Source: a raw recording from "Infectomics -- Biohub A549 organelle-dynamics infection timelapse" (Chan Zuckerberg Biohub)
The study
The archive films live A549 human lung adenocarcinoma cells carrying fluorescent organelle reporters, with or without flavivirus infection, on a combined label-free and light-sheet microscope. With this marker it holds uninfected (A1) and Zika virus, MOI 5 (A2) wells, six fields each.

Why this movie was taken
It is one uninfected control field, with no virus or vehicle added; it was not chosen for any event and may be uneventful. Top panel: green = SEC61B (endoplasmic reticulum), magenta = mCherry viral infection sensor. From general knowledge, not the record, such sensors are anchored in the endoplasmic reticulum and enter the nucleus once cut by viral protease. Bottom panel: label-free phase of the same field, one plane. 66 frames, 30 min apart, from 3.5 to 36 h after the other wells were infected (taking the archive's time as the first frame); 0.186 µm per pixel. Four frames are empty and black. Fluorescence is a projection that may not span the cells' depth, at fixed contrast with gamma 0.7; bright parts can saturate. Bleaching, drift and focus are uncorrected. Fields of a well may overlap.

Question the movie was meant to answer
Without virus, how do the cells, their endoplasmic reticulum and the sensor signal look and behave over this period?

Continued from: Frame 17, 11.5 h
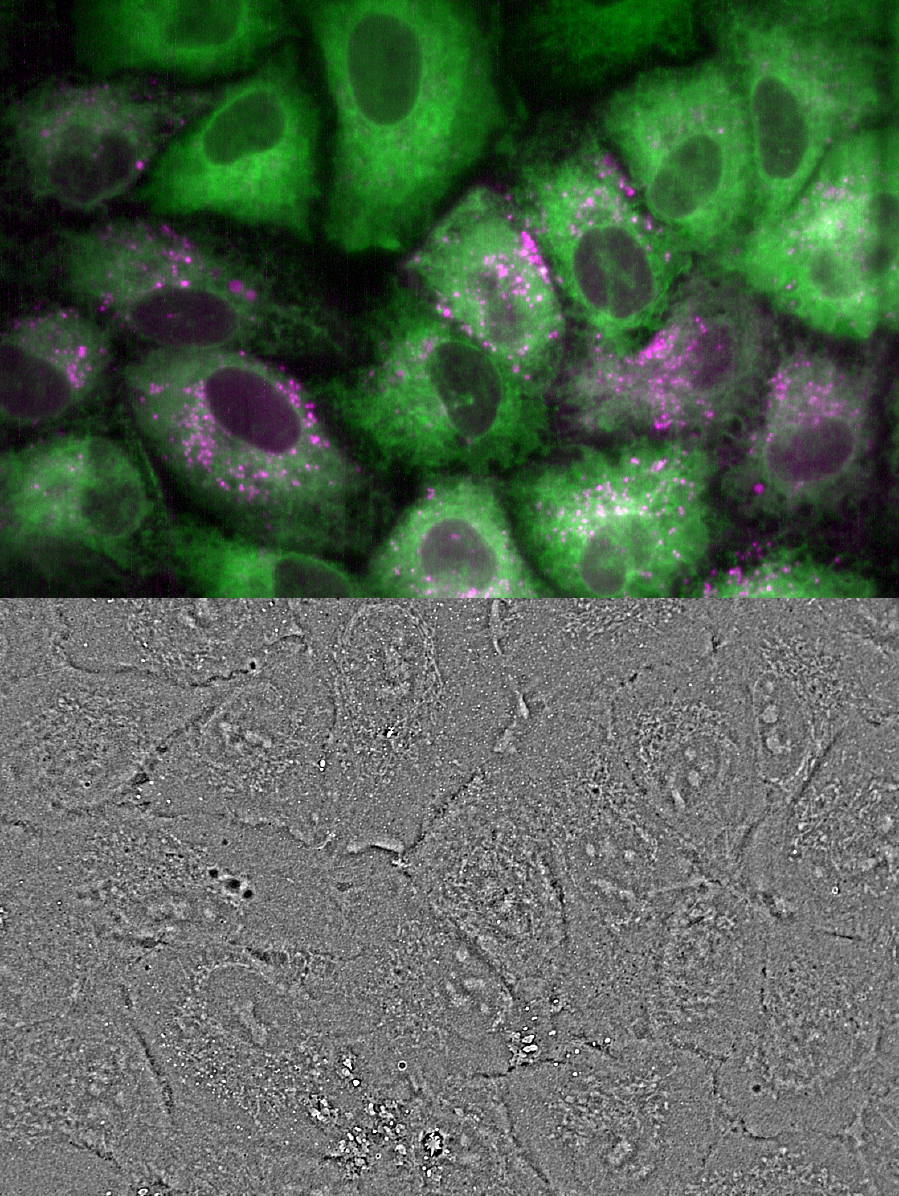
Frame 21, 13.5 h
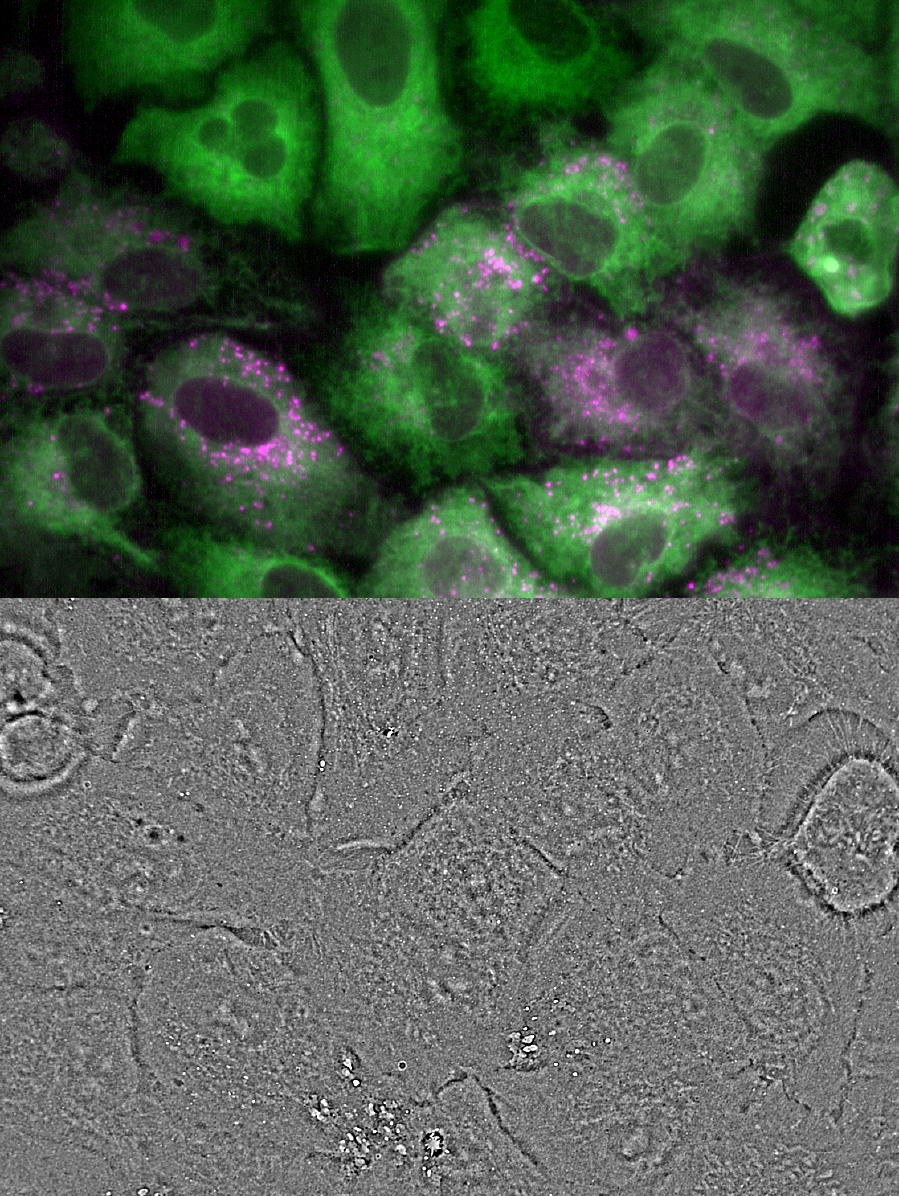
Two more cells have entered mitosis, showing that the uninfected sheet is still proliferating. The sensor-bearing dim-ER cell at far upper left was round by 13.0 h, and two rounded bodies lie there at 13.5 h, probably daughters just after cytokinesis. Both are too faint and thick to test for mitotic sensor leak. The bright-ER cell at right was still spread at 13.0 h, with SEC61B lines crossing its nucleus, but has now rounded on a fan of retraction fibres. The lines mark a folded envelope, perhaps early prophase infolding. Its SEC61B surrounds a dark core and its sensor puncta are scattered through the cytoplasm, so it is probably in early mitosis, with division yet to be seen.

At upper left, the lower daughter from the 9 h division has gone from one oval nucleus, indented by 12.0 h, to about three rounded lobes separated by SEC61B, without rounding. Deep envelope folding is likelier than true fragmentation, and its parent's bilobed nucleus suggests an inherited tendency.

The sensor-rich neighbour's nuclear haze is clearer, but its nucleus is also less covered by puncta and ER, so real sensor release is not established.

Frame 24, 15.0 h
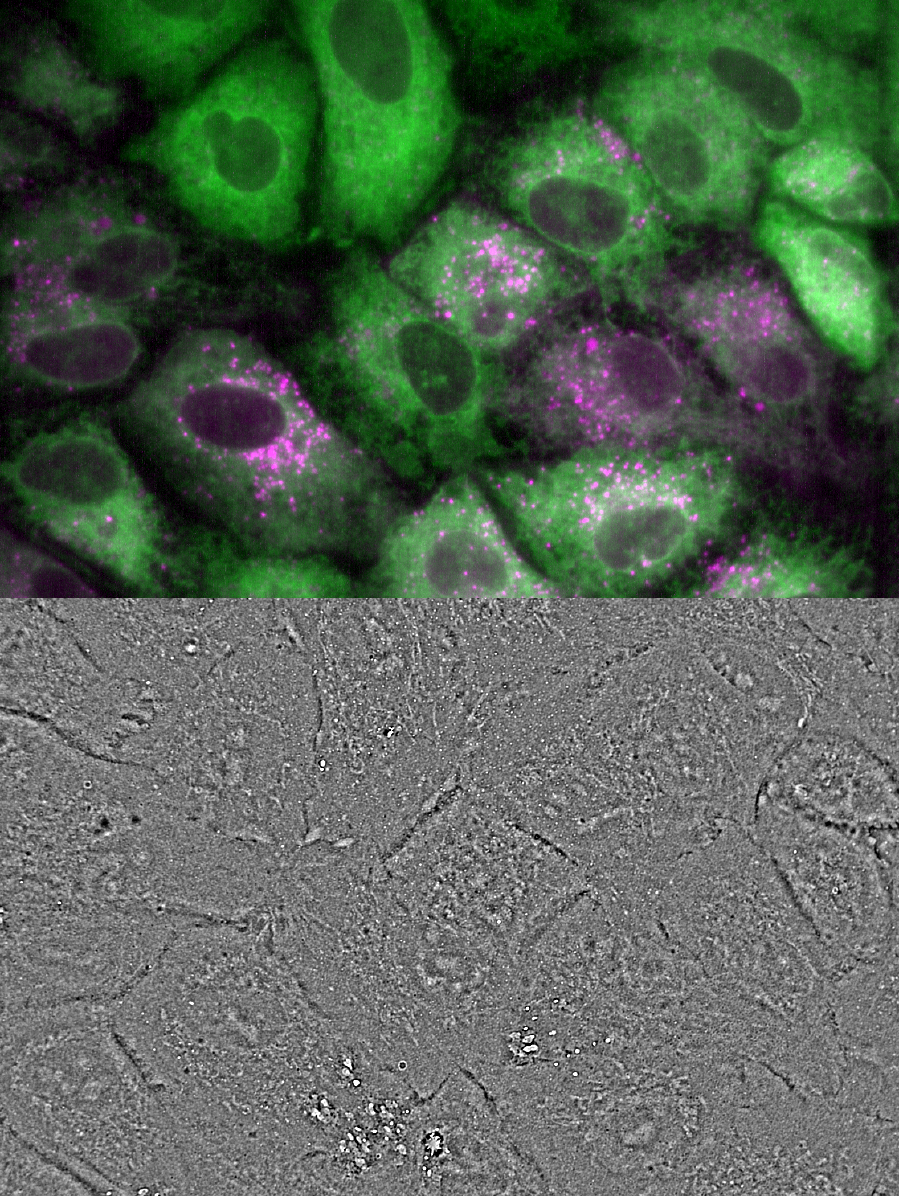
The right-hand bright-ER cell has completed division, confirming it was in mitosis: it was round at 13.5 h and had split into two angular daughters by 14.0 h. SEC61B outlines a nucleus in the upper one by 14.5 h, and by 15.0 h both have spread side by side along a shared border. Both inherited bright ER and some sensor puncta. Neither nucleus shows clear sensor enrichment, arguing against a large mitotic leak, although thick overlying ER could hide a small one. The far-upper-left pair has also flattened, supporting completed division there.

The three-lobed nucleus at upper left has coalesced stepwise into one large body with a small side lobe. Such smooth recovery without mitosis fits connected lobes whose SEC61B-lined folds opened, further weakening fragmentation.

In the cell at top centre, puncta have gathered from an arc into a cluster at its neighbour's border, so lysosome transport need not be perinuclear. The sensor-rich neighbour's nuclear haze shows no sustained rise.

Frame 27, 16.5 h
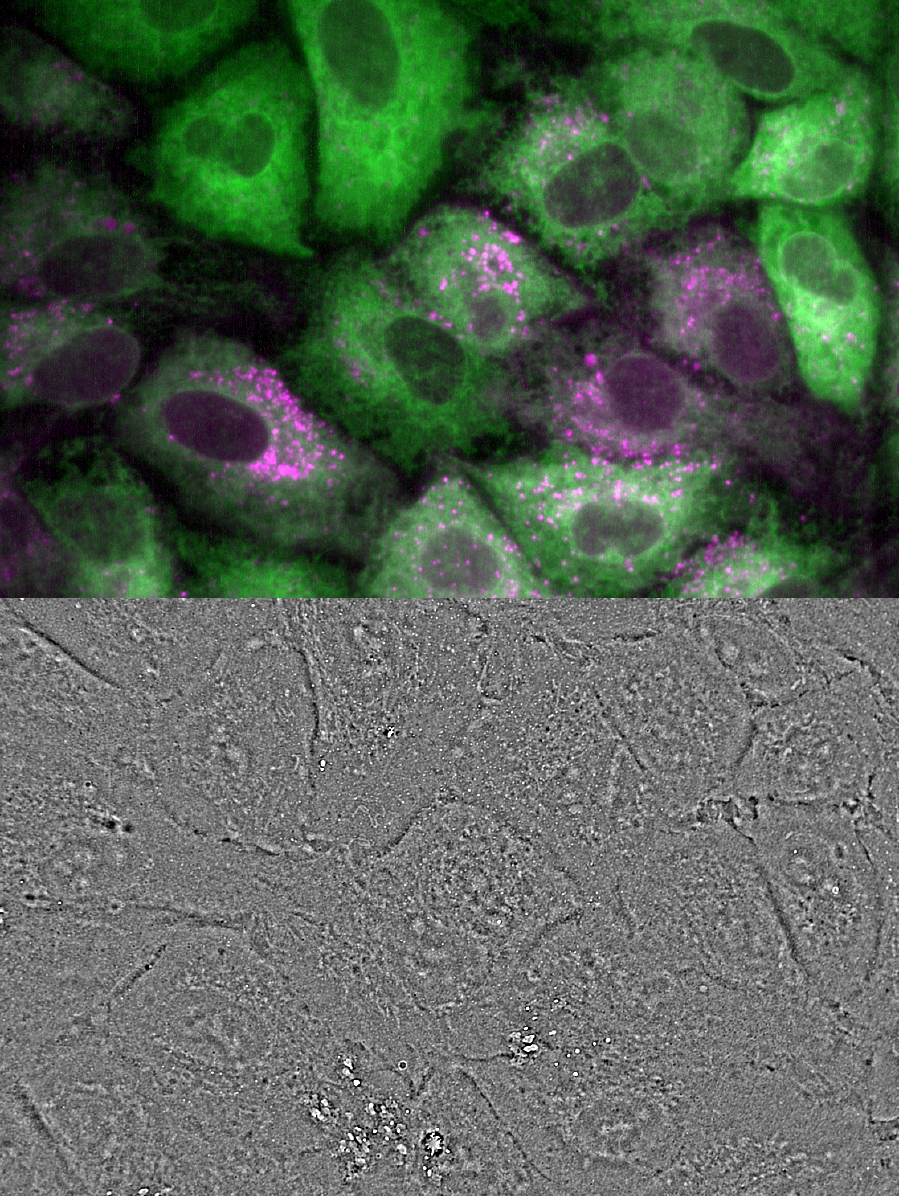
The right-hand daughters have flattened out of mitosis, and the lower one has built a folded nucleus. Its SEC61B outline appeared by 15.5 h, was a smooth oval at 16.0 h, and is indented into two joined lobes by 16.5 h. Cytoskeletal forces during re-spreading may be shaping the young envelope, so lobing is not confined to the upper-left lineage. With both nuclei now better exposed, neither shows clear sensor enrichment, which strengthens the case against a large mitotic leak.

At upper left, the nucleus I described as coalescing has folded back into two rounded lobes, so that opening was temporary. Repeated change without mitosis favours a reversible fold over fragmentation.

In the sensor-rich cell left of centre, puncta have drawn into a compact mass on one side of the nucleus, consistent with inward lysosome transport. Nuclear haze looks clearer in the two dim-ER cells beside the daughters, but their outlines also sharpened and puncta cleared the nuclei, so real sensor release remains unproven.

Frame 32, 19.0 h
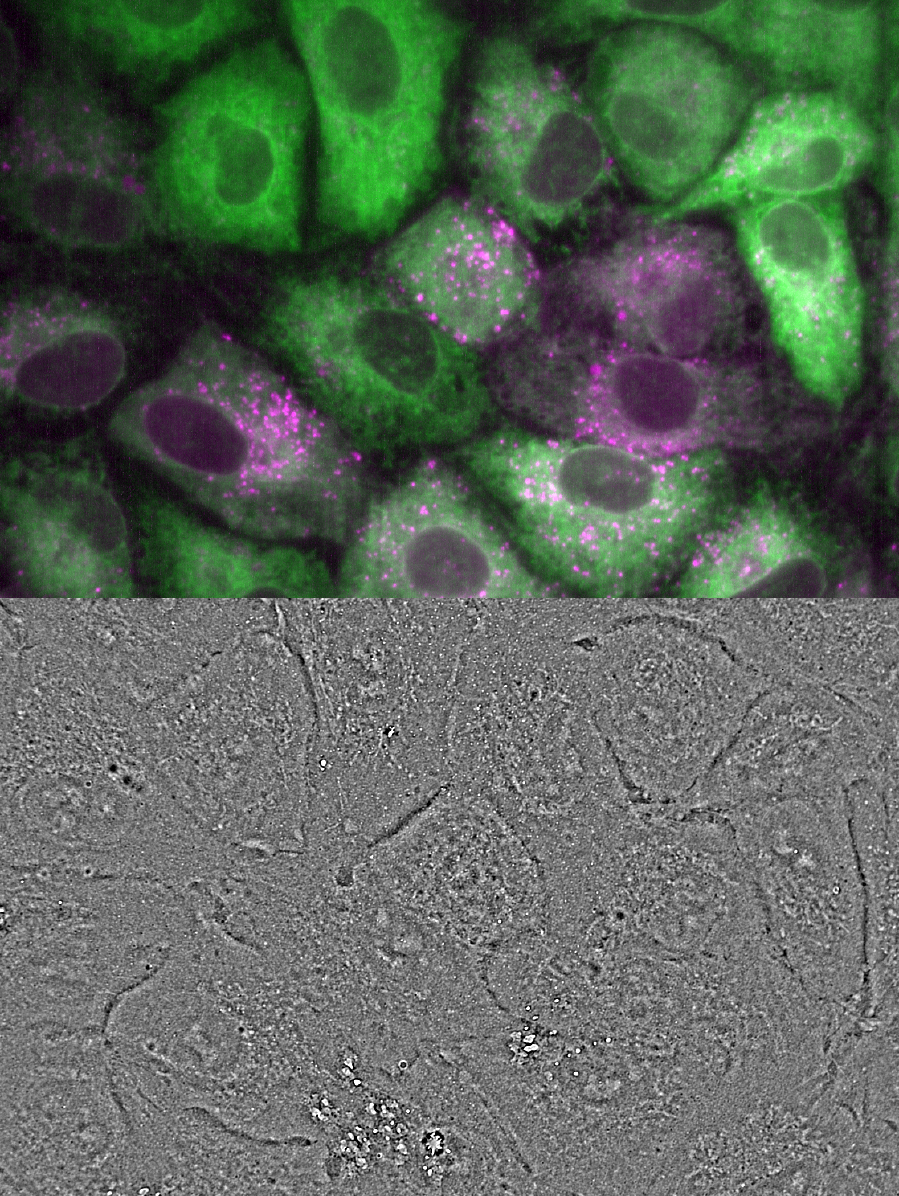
Several lobed nuclei have smoothed without their cells dividing, which supports reversible folding of the envelope. In the lower right-hand daughter, two lobes were still joined end to end at 18.5 h and had merged into one rounded oval by 19.0 h, so its post-mitotic folding was temporary. The upper-left nucleus drew its smaller lobe in stepwise and was nearly a single body at 18.0 h, but the lobe was out again at 18.5 h and a small remnant persists at 19.0 h. The notched nucleus in the lower-central punctate cell was already an oval by 18.0 h. Shifting cytoskeletal load or nuclear swelling could open such folds.

The central punctate cell has pulled in its pointed corner and become compact, and its nuclear outline faded by 18.0 h. Thickening is likelier than mitosis, because the rounding is slow and SEC61B shows no dark chromosome core, but an approach to division remains possible. Meanwhile the upper right-hand daughter has extended a tapered process along its neighbours, so it is crawling again.

In the sensor-rich cell left of centre, the puncta mass has loosened, so its inward gathering was reversible. Its nuclear haze, measured above the local background, shows no rise; the step to a brighter sensor signal at 18.5 h affects the whole field, bare ground included, so it is not release.

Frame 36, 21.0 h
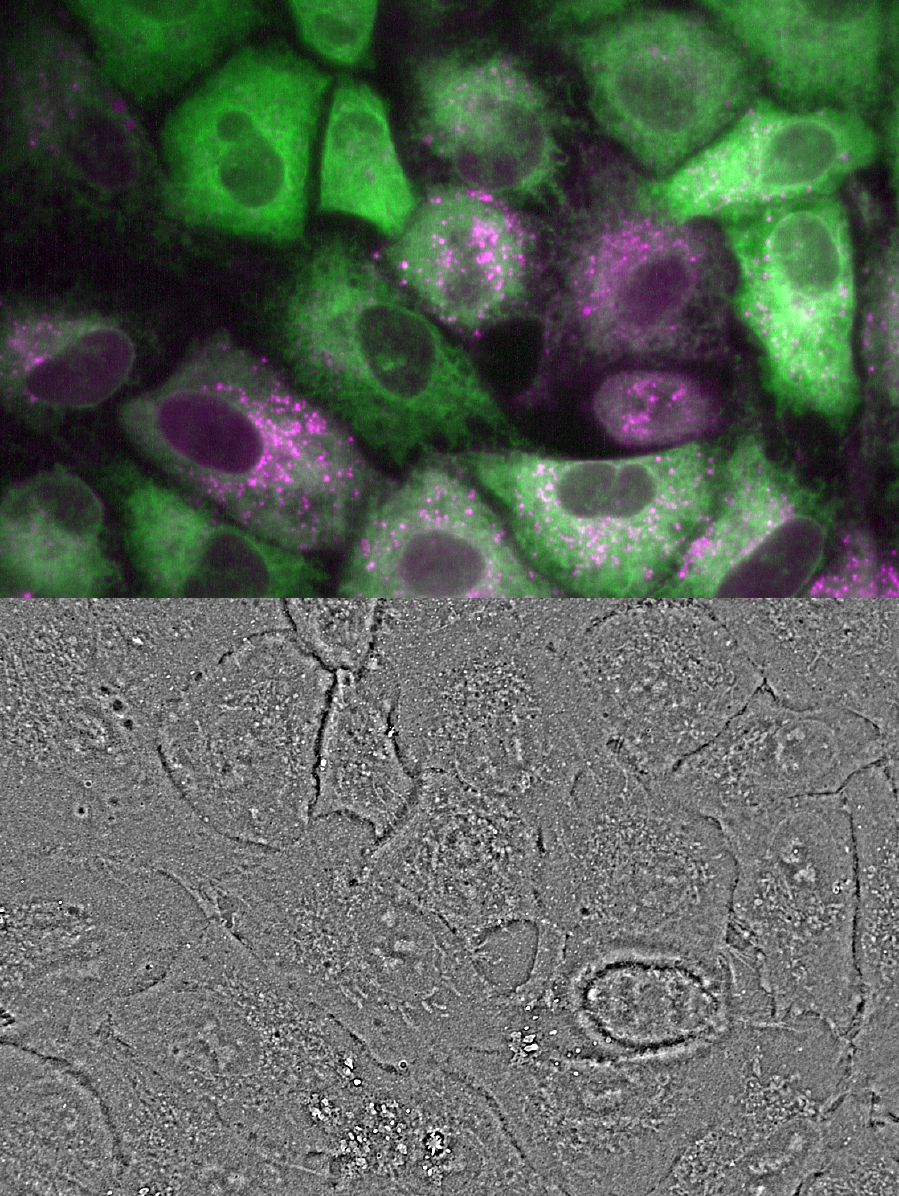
Mitosis has reached two more cells. The bright-ER cell at top centre was still spread at 20.0 h, then by 20.5 h had drawn up around a dark core on a fan of retraction fibres, some with swollen, SEC61B-containing ends. By 21.0 h two daughters meet at a narrow junction, each with a nuclear outline, and the lower one has re-spread along the fibre-marked ground.

The sensor-rich, dim-ER neighbour became spindle-shaped by 20.5 h and compact by 21.0 h, leaving bare substrate. Its nuclear outline and haze disappeared, probably because envelope breakdown mixed nuclear sensor with cytoplasm; its puncta persist. Division is not established, but its daughters would offer the best test yet of whether soluble sensor re-enters nuclei without virus.

The upper-left nucleus has refolded into two lobes, and the lower-central one gained a SEC61B-lined cleft in the last half hour, so smoothing was again temporary. The compact punctate cell has not divided and faintly shows its nucleus, favouring thickening over mitosis.

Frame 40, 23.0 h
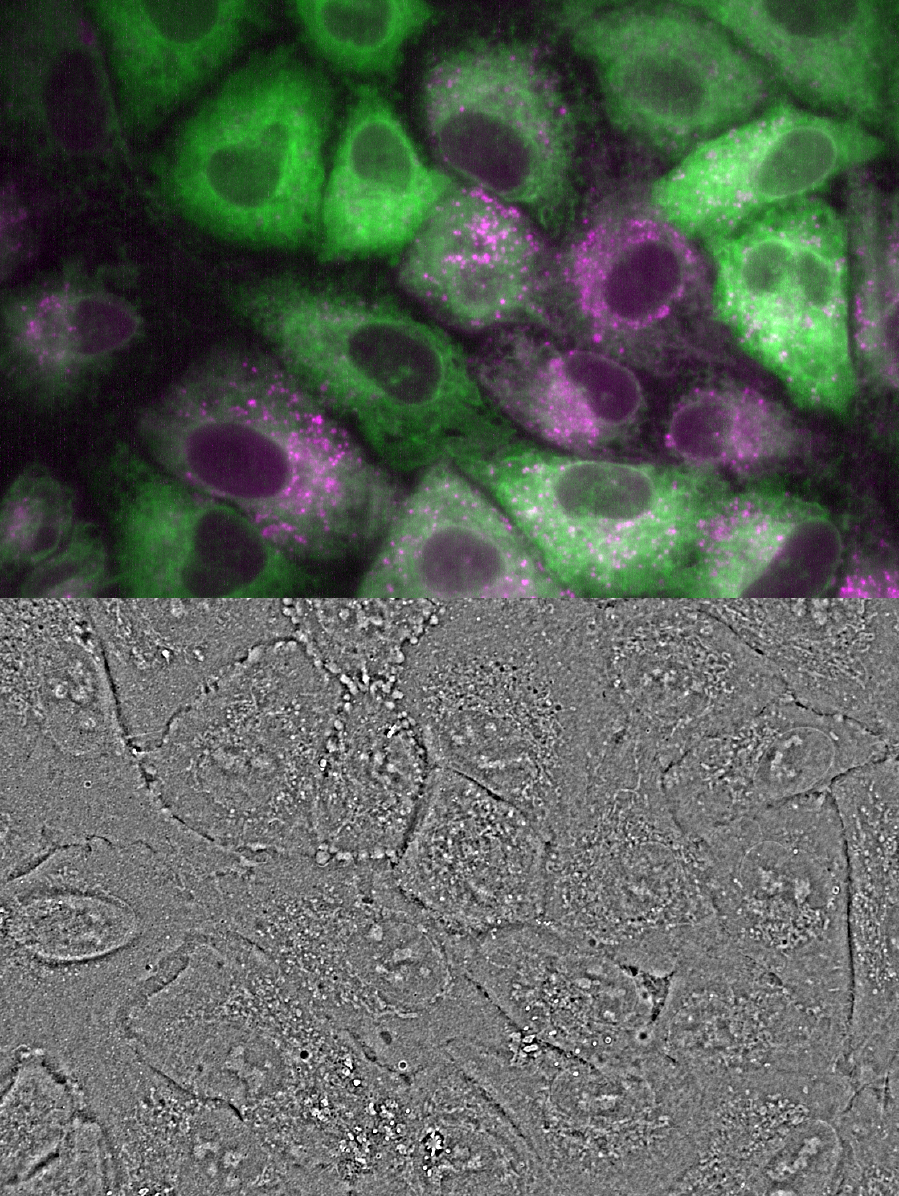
The sensor-rich neighbour has divided, providing the test set up at 21.0 h. By 21.5 h its daughters had separated, with sensor puncta clustered on their facing sides. As they re-spread, nuclei emerged by 22.0 h on the left and 22.5 h on the right, and the puncta ended up on the outer sides, probably through microtubule-based lysosome transport and nuclear repositioning. Both nuclei carry sensor haze again, about as strong above background as in the undivided dim-ER cell above and in their own mother at 20.0 h. Each nucleus is about 0.8 times as bright in sensor as the cytoplasm around it, but only 0.3–0.4 times in SEC61B. Overlying, out-of-focus ER alone should dim both alike, so some non-ER sensor probably re-enters nuclei without viral protease, although soluble sensor above or below the nucleus could contribute; no lasting excess follows mitosis.

At lower left, another cell rounded around an ER-poor core by 22.5 h and appears as two bodies at 23.0 h, probably new daughters.

The compact punctate cell is flattening into a polygon without dividing. The lower-central nucleus lost its cleft by 21.5 h, while the lower right-hand daughter's became two-lobed in the last half hour, again favouring reversible folding.

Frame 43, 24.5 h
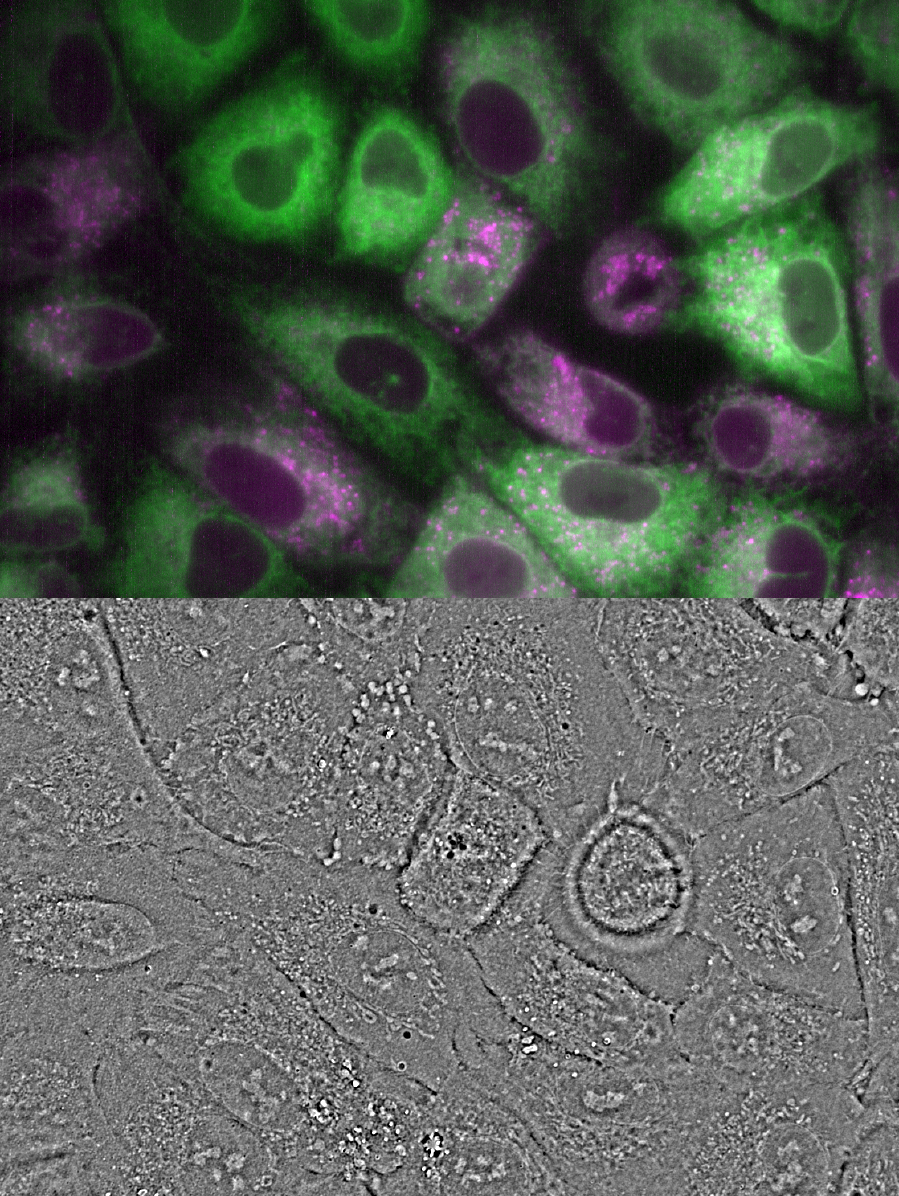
The undivided dim-ER cell above the recent daughters has itself entered mitosis. It was spread, with a hazy nucleus, at 23.5 h. By 24.0 h its nuclear outline was gone and its margins drawn in, leaving a tapered extension, and by 24.5 h it is round. Sensor puncta now flank a dark slit, probably a metaphase plate seen edge-on. The slit is darker than the surrounding cytoplasm, so the earlier haze probably was not chromatin-bound; soluble sensor, or out-of-focus light in the spread cell, fits better.

At the upper-right edge, a bright-ER cell rounded by 24.0 h and appears as two bodies by 24.5 h, probably new daughters. The lower-left pair is flattening, with a clear nucleus in the upper member, supporting completed division.

The lower right-hand daughter's lobes merged into one oval by 24.0 h, again without mitosis. The punctate central cell has drawn in again, so its flattening was temporary. The 21.5 h daughters keep their nuclear haze without a clear rise.

